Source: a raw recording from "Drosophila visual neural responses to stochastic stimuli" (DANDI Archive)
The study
The authors alter ion channel expression in single cell types of the fruit fly motion-detection circuit, image neurons in living flies viewing visual stimuli, and ask how the timing of excitatory and inhibitory inputs to the direction-selective T4 and T5 cells relates to the speed tuning of motion detection.

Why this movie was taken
It is one recording of many, from a collection covering control flies and flies with different channel manipulations; nobody chose it for what it shows. It shows Mi1 neurons (excitatory medulla inputs to T4) in the optic lobe of a female fly with RNAi against the potassium channel slowpoke in Mi1. GCaMP6f brightens as calcium rises. Two-photon, 930 nm excitation, one fluorescence panel. The clip is an excerpt (raw frames 10137-10916 of 11577), 4 raw frames averaged per movie frame, about 0.31 s apart, 0 to 59.69 s at the stated 13 Hz (a series header says 3 Hz, taken to be an error). Stored frames appear already motion-corrected, so black margins and jumps can occur; light smoothing, fixed contrast, no bleaching correction. Stripes or uniform flicker are probably stray stimulus light. The stimulus shown during the clip, its times, the scale and the orientation are not recorded.

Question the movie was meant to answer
Does the calcium signal of these Mi1 neurons change during the visual session, and if so where, when and for how long?

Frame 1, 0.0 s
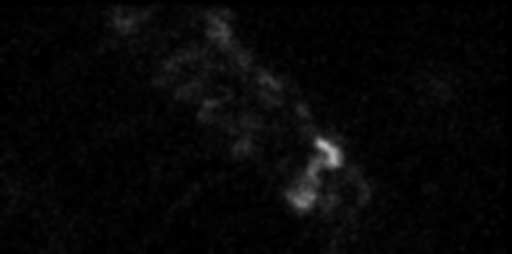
Mi1 neurons, repeated once per column of the fly's medulla, carry light-increment signals from lamina inputs such as L1 to T4 dendrites in the deep medulla. In other work they depolarise to brightening with graded voltage, and calcium entering through voltage-gated channels drives their cholinergic, excitatory output. Slowpoke is the calcium-activated BK potassium channel, which helps repolarise membranes after calcium enters; knocking it down in Mi1 could prolong or reshape the response, and so the timing of excitation reaching T4. That is the hypothesis behind the manipulation; one fly without a control cannot test it.

At the start most Mi1 processes hold little visible calcium signal. Faint GCaMP6f patches line up in an oblique row, with a second, looser group alongside, probably arbors of neighbouring columns in two medulla layers, though the layers cannot be assigned without a known orientation. One hooked neurite at the end of the row, continuing into a rounded swelling, is much brighter. That could mean raised calcium there, but also more indicator, a thicker process or better focus, since a single frame cannot separate resting brightness from activity. Patches that brighten and recover while their neighbours hold steady would point to calcium; a uniform flash across the field would suggest stimulus light.

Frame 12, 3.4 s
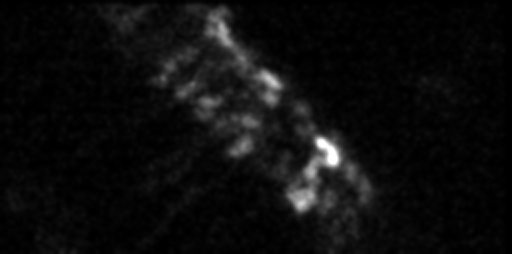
Mi1 neurons are cycling through brief, largely shared calcium rises. GCaMP6f signal along both arbor groups peaks briefly at 0.3 s, falls sharply to about 1.2 s, recovers by 1.8 s, sinks again over about a second, then surges between 2.8 and 3.4 s to its highest level so far. The hooked neurite dims almost to its neighbours' level in the troughs, so much of its earlier brightness was probably calcium rather than just dense indicator or thickness.

Common visual drive, such as widespread brightening, could depolarise many columns and open their calcium channels together. The faint glow outside the arbors, probably stray stimulus light, supports this: it drops by roughly 40% around 0.9 s and 2.2 to 2.5 s, then recovers at 2.8 s, one frame before the surge. It is far too weak to produce the arbor signal itself. Columns are not identical: those near the far end of the row stand out at 1.8 s, whereas those in the middle join strongly only at 3.4 s. The unchanged arbor shapes make focus drift less likely. Decay speed here also reflects GCaMP6f kinetics and the unknown input, so it cannot reveal an effect of slowpoke loss.

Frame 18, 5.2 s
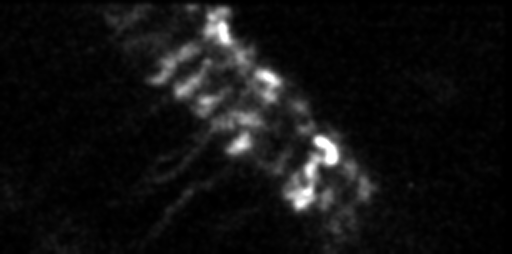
Mi1 calcium has moved from brief cycling to a sustained high state. GCaMP6f signal keeps climbing for about 0.6 s after the surge, then holds near that level from 4.0 to 5.2 s, with only small fluctuations and no trough like the earlier ones. GCaMP6f normally decays within a fraction of a second, so the plateau probably needs continued calcium entry, from maintained depolarisation or repeated inputs too close together to resolve. Slower repolarisation without slowpoke could contribute, but the unknown stimulus might explain it alone.

The inner arbor group gains most, its columns emerging as parallel, elongated processes, while the hooked neurite already looks saturated, hiding any further rise. Thin fibres running away from this group also become clearer, probably axons linking Mi1 arbors across medulla layers. Their calcium may be up too, but their visibility varies with image sharpness, so small focus shifts could contribute.

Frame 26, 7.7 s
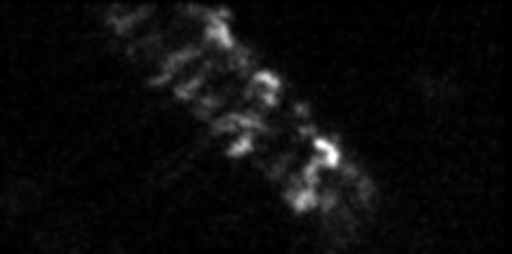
The Mi1 neurons are leaving their high-calcium state, unevenly across columns. The plateau wavers first: GCaMP6f dips at 5.5 s, and the inner columns are bright again by 6.2 s and still at 6.8 s. The signal then falls through 7.4 s to its lowest level of this interval at 7.7 s, so the high state lasted roughly 3.5 to 4 s. Calcium entry has probably dropped as excitatory drive eased, letting pumps and buffers clear the cytoplasm. The fall takes nearly a second, so input may have waned gradually, though slower repolarisation without slowpoke cannot be excluded.

The elongated inner columns lose most, while the looped outer arbor and the hooked neurite stay comparatively bright. At 6.2 s, the swelling beside the hook had dimmed while the inner columns recovered, which suggests local inputs on top of shared drive. The thin axons nearly vanish by 7.7 s, while a faint arbor at the far end holds or gains slightly; a small focus shift may therefore contribute.

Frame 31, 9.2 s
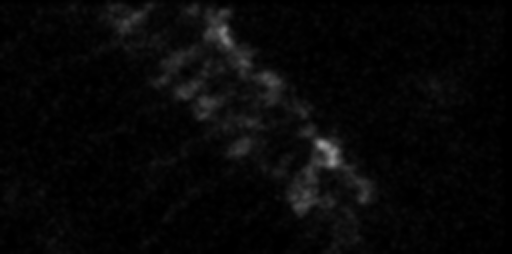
Calcium keeps draining from most Mi1 arbors, with no rebound like those of the early cycles. GCaMP6f falls fastest between about 8.0 and 8.6 s, then more slowly. The looped outer arbor and the inner columns near it, which still held signal at 7.7 s, fade to dim outlines, and the hooked neurite finally drops clearly, so it had shared in the decline late or behind saturation.

Including the earlier fall, the descent spans over 2 s, longer than GCaMP6f decay alone should take. The same arbors lost signal within about 0.6 s near the start, so slow clearance is not a fixed property of these cells. Waning excitatory drive is the simpler explanation, though a larger calcium load after the plateau could also slow clearance.

The arbor just beyond the hook also loses signal, but proportionally less than the hook, and one mid-row inner column nearly holds its level. Local input could sustain them, but the hook's outline also blurs by 9.2 s, so a small focus shift may contribute.

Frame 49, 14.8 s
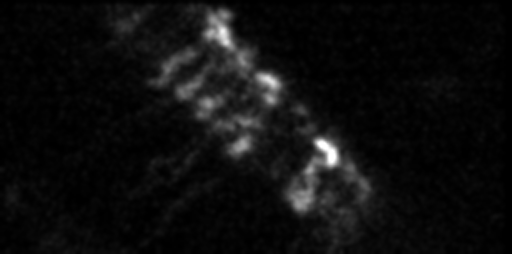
Mi1 calcium empties almost completely, then returns in two steps. GCaMP6f sinks through 10.2 s to a trough near 11.1 s, where even the hooked neurite is barely above its neighbours. Most of its brightness is therefore calcium-dependent, and its outline stays recognisable, so focus loss alone is an unlikely cause. Both arbor groups recover together by 12.0 s, hold for about a second, fade to a shallower trough between 13.2 and 13.8 s, then surge by 14.8 s. Shared excitatory drive rising and falling would explain this, though the stimulus is unknown.

Columns differ within that rhythm. The far-end and mid-row outer arbors bottom out at 13.2 s and are already recovering at 13.8 s, when the hook and its adjoining swelling are at their lowest; all then brighten strongly. The arbor beyond the far end of the row joins at 12.0 s but hardly gains in the final surge, which suggests column-specific input or, less interestingly, a slight shift in depth. The thin axons reappear at 12.0 and 14.8 s along with the arbors, supporting a calcium rise in them too.

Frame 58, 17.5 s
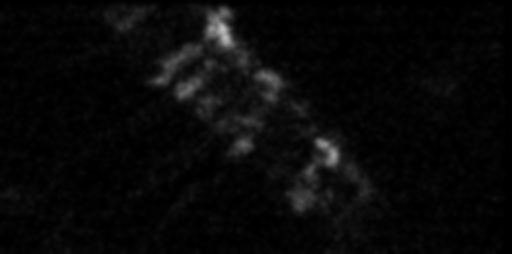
Mi1 calcium stays raised for about 2 s after the surge, then falls quickly. GCaMP6f sags at 15.4 to 15.7 s and rebounds at 16.0 s, when the hook and its swelling regain brightness and a thin axon stands out. The signal stays high at 16.6 s, drops within about 0.6 s and is lower still at 17.5 s. This second high state is shorter than the first and more clearly dented, as if separate excitatory inputs partly merged. Its quick fall again shows that these cells can clear calcium fast, so the slow descent after the first plateau probably reflects lingering drive, although the smaller load here could also help.

Columns again diverge. The outer arbor toward the far end keeps much of its signal, while one mid-row inner column fades and hardly joins the rebound. The faint arbor beyond the far end brightens slightly as the others dim, as it seemed to at 7.7 s. It may receive differently timed input, but a small depth shift could do the same.

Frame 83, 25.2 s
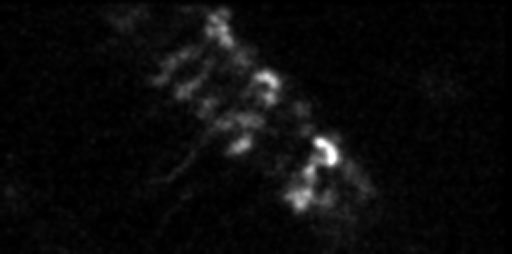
Mi1 neurons drain to another near-empty calcium state through small interrupting pulses, then refill in steps over almost 4 s. GCaMP6f rebounds at 18.2 s in both arbor groups and the hook, falls by 18.8 s, rises weakly at 20.3 s and bottoms out near 21.2 s, when even the hooked neurite is barely visible. The quick drop before 17.5 s was therefore only the start of a longer decline. That decline, of over 3 s, is a series of shrinking pulses, so repeated but weakening excitatory input explains its length better than slow calcium clearance does.

The refill is also stepped. A slight pulse at 21.8 s precedes a climb to 24.0 s in most arbors; the far-end arbor and nearby inner columns then lose up to half their signal by 24.6 s. By 25.2 s the far-end arbor only regains its earlier level, while the hook and its swelling nearly double or more and a thin axon emerges. Column-specific input on top of shared drive could explain this. The arbor beyond the far end stays faint and the one beyond the hook gains only modestly, suggesting different input timing or a small depth shift.

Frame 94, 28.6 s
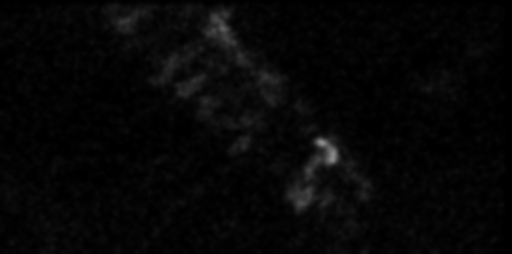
Mi1 neurons return to brief calcium cycles instead of settling into another plateau. After a last small gain at 25.5 s, GCaMP6f drops in nearly all arbors by 25.8 s, partly recovers at 26.5 s, sinks in most arbors to a trough at 27.4 s, surges at 27.7 s and collapses by 28.6 s. That last fall, mostly within about 0.6 s, shows that calcium can clear quickly here, so the slow descents probably reflect waning or repeated excitatory drive.

The final pulse recruits the whole row at first: at 27.7 s the hook and its swelling regain their 25.2 s level and the far-end arbor exceeds its own, while the mid-row arbors recover less. The columns then part. By 28.0 s the hook, swelling and mid-row arbors are already falling, whereas the far-end arbor and its neighbouring inner columns hold or gain for one more frame. The hook also stays bright through the 27.4 s trough. Local inputs, perhaps from different parts of the visual scene, probably ride on the shared drive.

The arbor beyond the far end again holds signal as others dim at 28.6 s, but the mid-row loop also smears, so a small depth shift may exaggerate that contrast.

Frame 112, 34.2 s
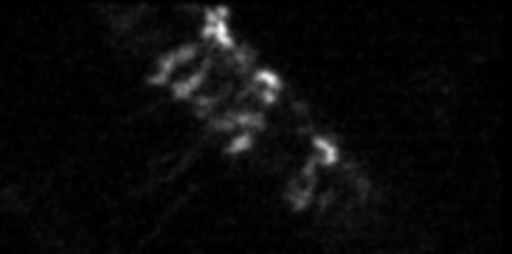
Mi1 neurons pass through a run of brief, shared calcium pulses, then build into one of the stronger surges so far. GCaMP6f rises in most arbors by 29.5 s, dips at 29.8 s, recovers at 30.2 to 30.5 s and sinks to a trough at 31.1 to 31.4 s. It jumps at 31.7 s, most strongly in the far-end arbor, nearly empties again by 32.6 s, then surges from 32.9 s to a high level at 34.2 s. Each onset takes only a frame or two, so separate excitatory inputs explain this better than one drive building slowly.

The columns do not share the final step equally. Between 33.2 and 34.2 s the far-end and mid-row outer arbors and several inner columns gain strongly, while the hook and its swelling change little; the hook is well below its brightest levels here, so saturation does not explain this. One mid-row inner column that was prominent at 29.5 s is no brighter at 34.2 s, again suggesting local input.

The arbors beyond both ends join the early pulses and the 31.7 s one but fade as the surge grows. Because the central arbors and thin axons sharpen at the same time, a small depth shift could exaggerate both changes.

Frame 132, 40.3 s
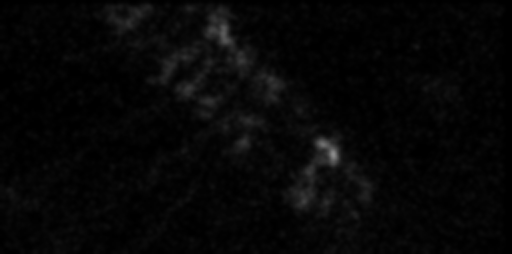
Mi1 neurons extend the surge into a high-calcium episode of about 3 s, with one dip, then drain towards another near-empty state. GCaMP6f sags in almost every arbor at 35.1 to 35.7 s and rebounds by 36.3 s to a higher peak near 36.9 s, when the thin axons brighten with the arbors, as two partly merged excitatory inputs would produce. Most of the loss comes between 37.5 and 38.5 s, followed by a low, slightly uneven tail to 40.3 s, so drive probably dropped quickly and little followed.

Columns again differ. The hook and its swelling are brighter at 36.3 and 37.2 s than at 34.2 s, and small arbors between the mid-row loop and the hook also join this later pulse. The mid-row loop then loses nearly all its signal while the hook keeps some, suggesting longer local input there. The arbor beyond the far end brightens with the episode, to a peak at 37.5 s, and halves in the shared collapse before regaining a little in the tail. Its input is therefore not consistently out of step with the rest.

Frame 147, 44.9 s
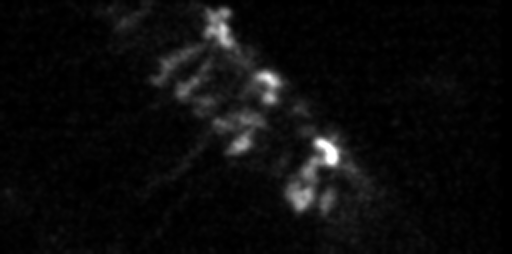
Mi1 neurons bottom out, pass through two weak shared calcium pulses, then surge strongly again. GCaMP6f is lowest near 40.9 to 41.2 s, rises in most arbors by 41.8 s, falls by 42.5 s, rises again at 42.8 s and sinks to a second trough at 43.7 s before jumping at 44.0 to 44.3 s. By 44.9 s the hook, its swelling and the mid-row loop gain further, while the far-end arbor and nearby inner columns level off, so input probably differs between columns near the peak.

This order broadly resembles the trough, small rise, shallower trough and surge between 11.1 and 14.8 s, about 30 s earlier; the dented high episode around 35 s also resembles the one around 5 s. A repeating visual stimulus could drive both, which would favour input over spontaneous cycling, but high episodes have returned about every 10 s, so a 30 s match could also follow from that shorter spacing. An exact 30 s repeat predicts a sag near 45.5 s and a rebound near 46 s.

The arbors beyond both ends join the small pulses but gain little in the surge. Differently timed input could explain that, though movement in depth remains possible.

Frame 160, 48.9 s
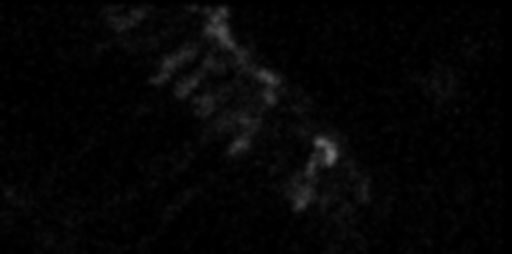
Mi1 neurons carry the surge into a high-calcium episode of about 4 s, then lose most of it almost together. GCaMP6f climbs to 45.5 s, when two thin axons stand out, sags at 45.8 s, rebounds to its highest level at 46.2 s, sags more deeply at 46.8 s, recovers by 47.7 to 48.0 s and eases at 48.3 s. By 48.9 s nearly every arbor has collapsed, so shared excitatory drive probably ended abruptly. This fast loss after a long episode makes calcium load a weaker explanation for the slow descent after the first plateau.

The predicted sag and rebound did occur, each within about 0.3 s of the forecast. That is encouraging but weak evidence for a 30 s repeat, because every long episode so far contains such dents, and the deeper sag here is at 46.8 s. The faint stray light outside the arbors shows no matching 30 s pattern, so an exact repeat of overall scene brightness is unlikely.

The small arbors between the mid-row loop and the hook, and those beyond the hook, also brighten at 45.5 to 46.2 s, so the latter do not always miss a surge. The arbor beyond the far end holds until 48.6 s, then falls with the rest.

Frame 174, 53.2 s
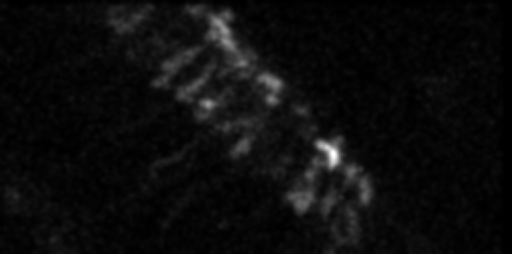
Mi1 neurons stay near empty for about 4 s, apart from weak pulses, then refill abruptly and almost together. After the collapse at 48.9 s, GCaMP6f makes small shared rises at 50.2 s and 52.0 to 52.3 s, with troughs near 50.8 s and 52.9 s. The low period is therefore punctuated by weak excitatory inputs, and it gives no sign of a slow clearance tail after the collapse. The far-end arbor keeps slightly more signal than the mid-row loop in most of these frames.

At 53.2 s the hook, its swelling, both main arbor groups and a thin axon surge within a single frame. The faint glow away from the arbors, probably stray stimulus light, rises at the same time to a level not reached before. A sudden brightening of the scene is therefore the likeliest cause: Mi1 is an ON cell, and lamina input would depolarise all columns together. The weak glow cannot itself account for the arbor signal. The rise also shows that bleaching did not cause the trough. The arbors beyond the hook join strongly and the one beyond the far end brightens modestly, so these peripheral arbors are not consistently out of phase with the rest.

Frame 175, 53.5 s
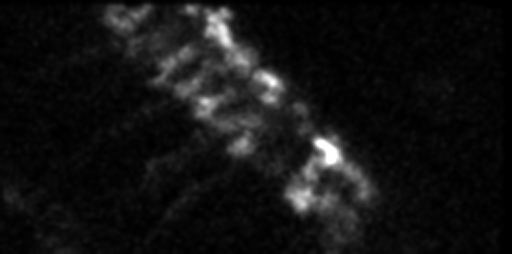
Mi1 neurons are still loading calcium, so the surge had not peaked at 53.2 s. Within about 0.3 s, GCaMP6f nearly doubles in most arbors: the mid-row loop, the far-end arbor, the elongated inner columns beside it, the lower inner columns and the small arbors between loop and hook all gain by roughly two thirds or more, and the swelling beside the hook doubles. The hook's bright area widens, but saturation hides its true gain. Excitatory drive is still holding calcium channels open, although the indicator's own rise time may add a little lag.

The faint light outside the arbors rises only slightly further, to about 1.7 times its usual level, after having made most of its jump one frame earlier. That order fits a bright step in the stimulus followed by the cells' response; scattered GCaMP6f light should instead have risen in proportion to the arbors. The leak is tiny beside the arbor signal, so it is a clue to the stimulus and not the cause of the brightening.

The arbor beyond the far end nearly doubles too, which strengthens the case that it is not consistently out of phase with the others and that this input reaches the whole row.

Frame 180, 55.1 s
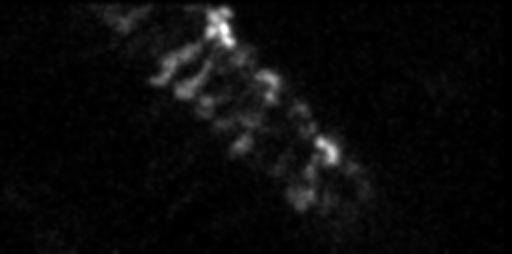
Mi1 neurons reach their calcium peak near 53.8 s, then lose part of it while the scene is probably still bright. The stray light outside the arbors stays at its raised level until 54.8 s, yet from 54.2 s GCaMP6f falls steadily in the mid-row loop, lower inner columns, the swelling beside the hook and the arbors beyond it, by about 40 to 60% at 54.8 s. Such a sag under steady light fits the known Mi1 response to full-field light, a transient that relaxes to a plateau and that feedback inhibition from C2 helps to limit (PMC13211874). By 55.1 s the stray light has dropped by nearly half, and the hook and mid-row arbors fall further. Thin axons stand out at the peak; sharper focus than at 53.5 s probably adds to that gain.

The far-end arbor loses only about a tenth by 54.8 s, and its two neighbouring elongated inner columns dip at 54.5 s, then hold as the rest dim. These columns may adapt less or receive stronger local input, although a small depth shift could sharpen them. The arbor beyond the far end fades with the majority.

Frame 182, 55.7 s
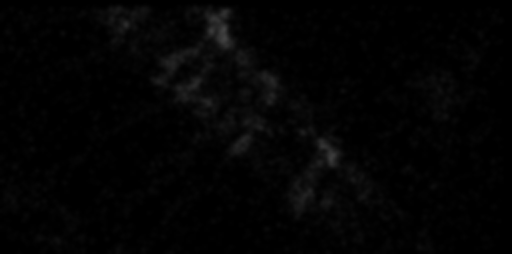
Mi1 neurons finish the episode with a shared, rapid loss of calcium, most likely because the light went off. The stray light outside the arbors falls at 55.1 s and by 55.4 s is less than half its usual level before the flash, and GCaMP6f follows: it drops by roughly half or more in most arbors by 55.4 s and keeps dropping to 55.7 s, including in the far-end arbor and the elongated inner columns that had held out. The earlier, uneven loss is therefore a first phase, under steady light, and this is a second, at light-off.

Darkness should remove the ON drive to every column at once, closing calcium channels while pumps and buffers clear the cytoplasm. In other work Mi1 calcium likewise returns to baseline at light offset (PMC13211874). A fall this fast is close to what GCaMP6f itself allows, so these cells need not clear calcium slowly despite slowpoke RNAi, although residual channel and the missing control limit that inference.

The far-end arbor and the hook keep the most signal, as expected from their higher starting levels. The faint arbor beyond the far end falls by more than half as well, so the loss spares no part of the row. Outlines soften but stay in place, so focus loss alone is an unlikely cause.

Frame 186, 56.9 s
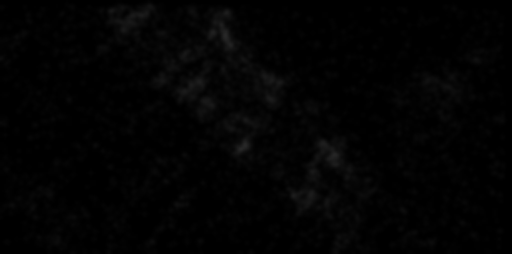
Mi1 neurons settle into the lowest calcium state of the recording so far, so the collapse seen by 55.7 s was nearly complete. GCaMP6f drops one step further by 56.0 s, mainly in the looped mid-field arbors, the far-end arbor and the hook, and both main groups then stay below every earlier trough. The stray light outside the arbors is also lower than at any time before the flash, so the scene is probably dark. Apart from a slow dimming of the far-end arbor and hook, the signal hardly changes: the frame-to-frame flicker that filled the earlier troughs has almost vanished.

Losing both the pulses and the residual signal in darkness suggests that visual input sustained much of the earlier cycling, including some calcium in its troughs. With that ON drive gone, calcium entry and pumping are close to balance.

The arbor beyond the far end holds its faint signal as others fade, and the lowest inner column stays visible. Resting indicator fluorescence is the simplest explanation. Small frame-to-frame differences among the inner columns are within noise, so no new pulse has begun.

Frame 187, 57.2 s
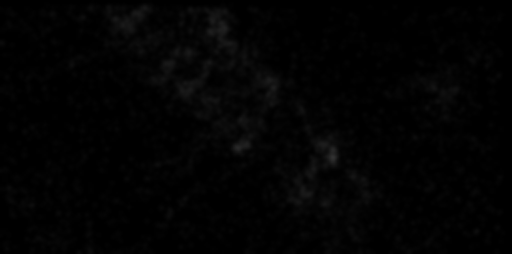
Mi1 neurons stay in their low-calcium state, with no new pulse. GCaMP6f in both main arbor groups and the hooked neurite changes by no more than the small differences between recent frames. Calcium entry is probably still close to balance with pumping, with little excitatory drive arriving. The low state has now lasted more than 1 s since the collapse.

One elongated inner column loses its sharp streak and becomes patchier, while parts of the mid-field loop become slightly easier to follow. Such mixed, faint changes fit photon noise or a slight tissue shift better than a new input. The lowest inner column and the hook remain the clearest structures, and the other arbors stay faintly detectable in their usual places. The tissue therefore has not simply left focus; the remaining signal probably reflects resting calcium and indicator fluorescence, although weak local input cannot be excluded.

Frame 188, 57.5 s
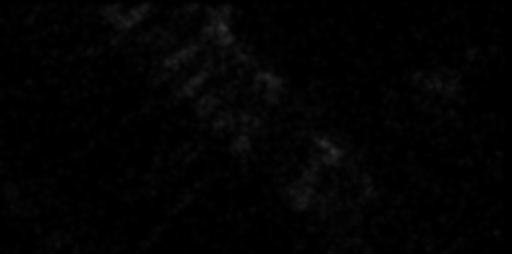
Mi1 neurons remain in their low-calcium state, now for about 1.5 s, and no shared pulse has begun. GCaMP6f stays faint in both main arbor groups, the hook and the arbors beyond the two ends, so excitatory drive is probably still minimal and calcium entry close to balance with pumping.

Two elongated inner columns regain their streaked outlines, while the lowest inner column, one of the clearest structures at 57.2 s, becomes dimmer and more diffuse. Opposite changes this small, in columns lying side by side, fit photon noise or a slight tissue shift better than new local input. The lowest column's fading also makes sustained local input a weaker explanation for its earlier visibility. If the streaks mark the start of renewed drive, they should strengthen together with the outer arbors and the hook, which have not clearly gained here.

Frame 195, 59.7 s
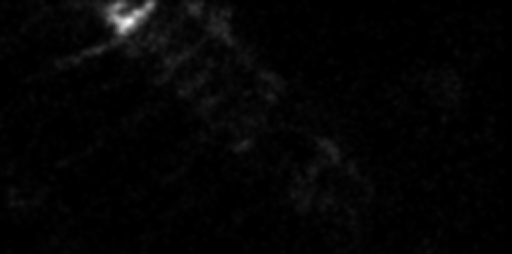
One Mi1 arbor, the one beyond the far end of the row, escapes the low-calcium state alone. It stays faint through 58.5 s, doubles at 58.8 s, brightens further by 59.1 s, slips slightly at 59.4 s and surges at 59.7 s, above even its level in the bright episode near 53.8 s. A thin process leaving it, probably its axon, climbs from about 58.5 s and more than doubles in the last frame, so calcium probably rises in both compartments. A diffuse halo and a tiny arbor beside it, toward the far end, also gain at 59.7 s, partly perhaps as scattered light from the bright arbor. The main outer arbors and the hook stay at their low level, so the streaks at 57.5 s did not announce a shared pulse.

The stray light far from this arbor stays near its dark level, so a second full-field flash is unlikely. A small bright feature entering the receptive field of this one column could drive it, as expected if columns map visual space. The other arbors keep their positions and brightness, which makes a depth shift an unlikely main cause, although it cannot be excluded. The clip ends here, leaving the event's duration and any spread to neighbouring columns unknown.

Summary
Mi1 neurons receive light-increment signals through lamina inputs such as L1 and excite T4. Depolarisation opens their calcium channels, GCaMP6f reports the entry, and repolarisation, pumps and buffers reverse it. Here calcium rose and fell repeatedly across many arbors, probably following shared visual drive with column-specific input on top.

After brief cycles, the arbors surged at 3.4 s, stayed high until about 7 s and drained to a trough near 11.1 s. They surged again at 14.8 s, emptied through small pulses by 21.2 s and refilled by 25.2 s. Short, spatially uneven pulses followed, including one at 27.7 s. High episodes then ran from about 34 to 37.5 s and 44.3 to 48.3 s, the second ending in collapse by 48.9 s. Between about 53.2 and 55 s the faint light outside the arbors jumped and then fell below its earlier level, probably a flash followed by darkness; Mi1 calcium peaked near 53.8 s, sagged while the light stayed up, and collapsed by 55.7 s to the lowest, steadiest state of the clip. One arbor beyond the far end then brightened alone from 58.8 s. Late peaks remained strong, so bleaching did not dominate.

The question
Yes, Mi1 calcium changes, but the movie answers only partly. Both main arbor groups, the hooked neurite and its swelling, and at times the thin axons, brighten and dim repeatedly. Individual pulses last under 1 s and high episodes about 2 to 4 s. The 14.8 s frame shows a shared surge, 40.3 s a drained state, 55.1 s an uneven decline and 59.7 s one arbor active almost alone. Stable arbor positions make focus an unlikely main cause, although depth shifts complicate small differences. Stray light is far too weak to create the arbor signal, but it hints at the stimulus: its frame-to-frame changes tend to lead arbor changes by about 0.3 s, and pulses nearly vanish once it drops. Much of the activity is therefore probably visual, though without the stimulus log this remains an inference. Without matched stimuli in controls, slowpoke's role cannot be judged.

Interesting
Major episodes begin near 3.4, 14.8, 25.2, 34.2 and 44.3 s, about 9 to 11 s apart, and the slow pattern resembles itself after about 30 s. Mi1 calcium in a control fly from the same dataset also recurs roughly every 10 s, so the spacing need not come from slowpoke loss. A repeating stimulus or a slow internal rhythm could pace it; the stray light shows little of it. My confidence that the spacing is real is moderate. Aligning the full recording to the stimulus log and imaging in darkness would test this.

At the probable light-off, calcium falls by half or more per 0.3 s frame, so these cells can clear it quickly. Several slower declines are really strings of shrinking pulses; the one from 7 to 11 s is smooth, and lingering drive probably explains it, though altered repolarisation could contribute. Identical flashes in control and slowpoke RNAi flies, with voltage imaging, would separate these.

Columns diverge: under the steady light the far-end arbor and neighbouring inner columns sag least, and at 59.7 s one peripheral arbor and its probable axon brighten alone, above their flash response. Different adaptation or local visual input is plausible, with moderate confidence for both. Receptive-field mapping with volumetric imaging and a calcium-insensitive marker would distinguish input from movement.

